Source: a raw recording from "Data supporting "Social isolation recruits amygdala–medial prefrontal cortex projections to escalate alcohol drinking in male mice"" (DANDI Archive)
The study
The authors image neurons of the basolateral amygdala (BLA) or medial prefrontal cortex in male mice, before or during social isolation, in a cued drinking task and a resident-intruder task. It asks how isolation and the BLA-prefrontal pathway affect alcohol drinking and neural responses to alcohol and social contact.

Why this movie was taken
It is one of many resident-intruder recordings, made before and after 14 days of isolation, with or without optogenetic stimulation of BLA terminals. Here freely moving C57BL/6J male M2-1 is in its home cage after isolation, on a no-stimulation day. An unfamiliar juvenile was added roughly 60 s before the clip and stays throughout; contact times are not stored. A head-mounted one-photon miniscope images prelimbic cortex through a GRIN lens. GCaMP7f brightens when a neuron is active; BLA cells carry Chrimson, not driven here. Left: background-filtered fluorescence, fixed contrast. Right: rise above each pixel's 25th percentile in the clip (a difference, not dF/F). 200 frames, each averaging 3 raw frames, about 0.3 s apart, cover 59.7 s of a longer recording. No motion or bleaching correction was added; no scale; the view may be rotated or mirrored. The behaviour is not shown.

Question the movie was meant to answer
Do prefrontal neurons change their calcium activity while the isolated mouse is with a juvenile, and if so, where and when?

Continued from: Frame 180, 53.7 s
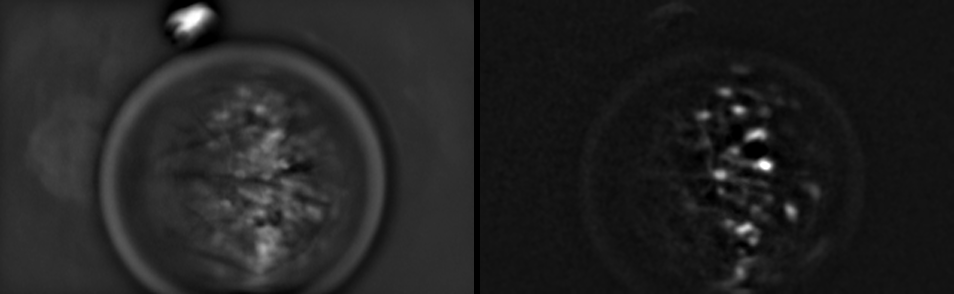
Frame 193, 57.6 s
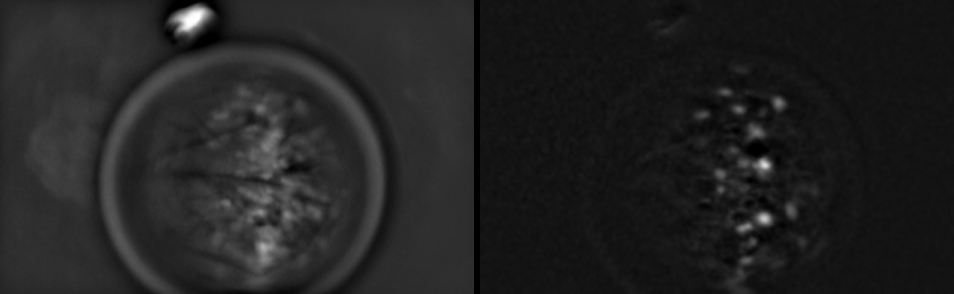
Prelimbic activity winds down across most of the field, then two neurons on opposite sides of the vessel start firing. The arc-shaped signal and most of the cells active at 53.7 s dim steadily over about three seconds, slower than decay from one burst, so their spiking probably tapers as excitation falls. The neuron next to the vessel stays the brightest in the field but has been declining throughout, losing over 40 percent by 57.6 s, which display saturation hides at first.

On the near side, beside a fading elongated signal, a neuron is diffuse at 56.4 s, compact by 57.0 s and among the strongest by 57.6 s. It keeps growing after the vessel streaks of 56.4 s clear, which favours a real spike burst. Across the vessel, a far cell emerges at 57.0 s and strengthens by 57.6 s. These close onsets could share an input, but two cells cannot show it.

The thin line seen at 53.7 s persists to about 55 s while the tissue shifts one way and then returns, and fades before the somata at its ends. A neurite whose calcium cleared faster fits this at least as well as a tissue edge. The arc rounds as one part fades faster than the rest, perhaps because it combines two neighbours. The juvenile's role remains untested.

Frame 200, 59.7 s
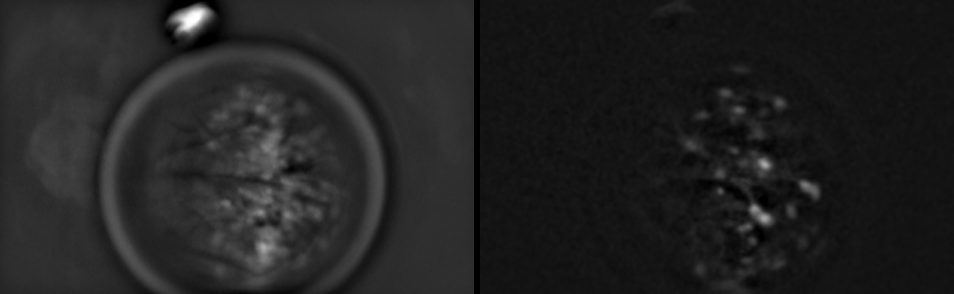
Prelimbic activity ends the clip as it began: a few neurons join while those already active wind down. Along the vessel, farther toward the lens rim, the neuron seen around 46 to 50 s is faint at 58.2 s, strengthens through 58.8 and 59.1 s and elongates by 59.7 s. It persists at 59.1 s, when streaks are few, so a fresh burst is likely, and an adjoining cell brightening from 59.1 s accounts for the lengthening. The near-side neuron recruited at 57.0 s and the sustained cell next to the vessel dim slowly, as expected if firing tapers. A small near-side cell by the vessel, active twice before, brightens again at 57.9 to 58.2 s, then fades.

At 59.7 s the recruited neuron gains a second lobe and a thin curved line. The lobe grows over the last two frames while the tissue barely moves, so an adjoining cell is likely; the line borders a new dark band seen in one frame only, so it could be a dendrite or a local tissue change. A diffuse spot across the vessel, growing from 59.4 s, is also uncertain.

Over the minute, these neurons fire in sparse, shifting sets on both sides of the vessel, several of them more than once; without contact times, none can be called socially driven.

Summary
Prelimbic neurons report spiking through GCaMP7f: calcium entering during firing brightens a cell, and the signal fades as calcium is cleared. Activity stayed sparse and kept changing hands, yet many of the same cells returned. At 0 s a near-side cell or cluster dominated, then faded within about four seconds. A cell across the vessel fired from about 7 s, rose again near 12.5 s and was still visible at 16.2 s. After a lull near 19 s, cells on both sides joined in steps until about 27 s, including ones that had fired at 3 and 5 s. The site that dominated at 0 s then gave one prolonged response (28.5 to 32.4 s). Clustered onsets began around 33 s and grew into the largest surge, from about 36.3 s to a peak near 38.4 to 39 s, which then waned unevenly. The near-side pair peaked at 45.3 s and declined steadily afterwards, as other cells rose around 47 and 53 to 54 s. Fewer, dimmer cells remained at 59.7 s. Sideways tissue displacement recurred but stayed well below a cell's width.

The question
The movie answers this partly. Prelimbic neurons do change their calcium activity while the juvenile is present, on both sides of the vessel, and the cells remain after displacement is allowed for. Activity is strongest at 36 to 41 s, with further rises near 45, 47 and 53 to 54 s. Onsets cluster in time more than expected if the cells were independent. The lens rim brightens on all visible sides with the surge while the tissue barely moves, so a broad rise in fluorescence, probably neuropil and out-of-focus neurons, accompanies it; a blood-flow or slight focus contribution cannot be excluded. In other work calcium transients in prelimbic neurons, especially GABAergic ones, correlate with social behaviour [PMC9432833], but this movie cannot show that the juvenile causes anything. It contains no period without him, no contact times and no view of behaviour, and one clip cannot reveal an effect of isolation.

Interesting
1. The same sites fire repeatedly: one cell across the vessel at about 3, 23.5 and 35 s, a near-side cell at about 5.5, 22 and 28.5 s, and the near-side site of 0 s again near 30 s. About half of the separable active sites rise at least twice. A limited set of cells may be re-engaged by recurrent excitation or by returning input. Confidence is high that the sites match and low about the cause. Source extraction over the whole recording, aligned to contacts, would test it.

2. The surge at 36 to 39 s spans both sides of the vessel. Across the clip, summed activity does not follow tissue displacement, so movement of the image is unlikely to create it. A shared input or arousal change is plausible; confidence is moderate for clustering and low for its cause. Synchronised accelerometer, pupil and contact records would separate these.

3. Signals here halve in about 3.6 s, and rarely in under two, whereas in three other recordings of this study the fastest halve in under one. Tapering or repeated spiking could explain this, as could stronger calcium buffering by the indicator in this animal. Confidence is moderate for the difference and low for the cause. Spike inference checked against evoked responses would test it.

4. Close neighbours often show opposite trends, as in the vessel-side group at 36 to 37 s and 44.7 to 46.8 s. They may receive different inputs or compete through local interneurons. Confidence is moderate for the differing activity and low for competition, because overlaps weaken mutual silencing. Shuffled correlations against distance, then silencing interneurons during imaging, would test it.

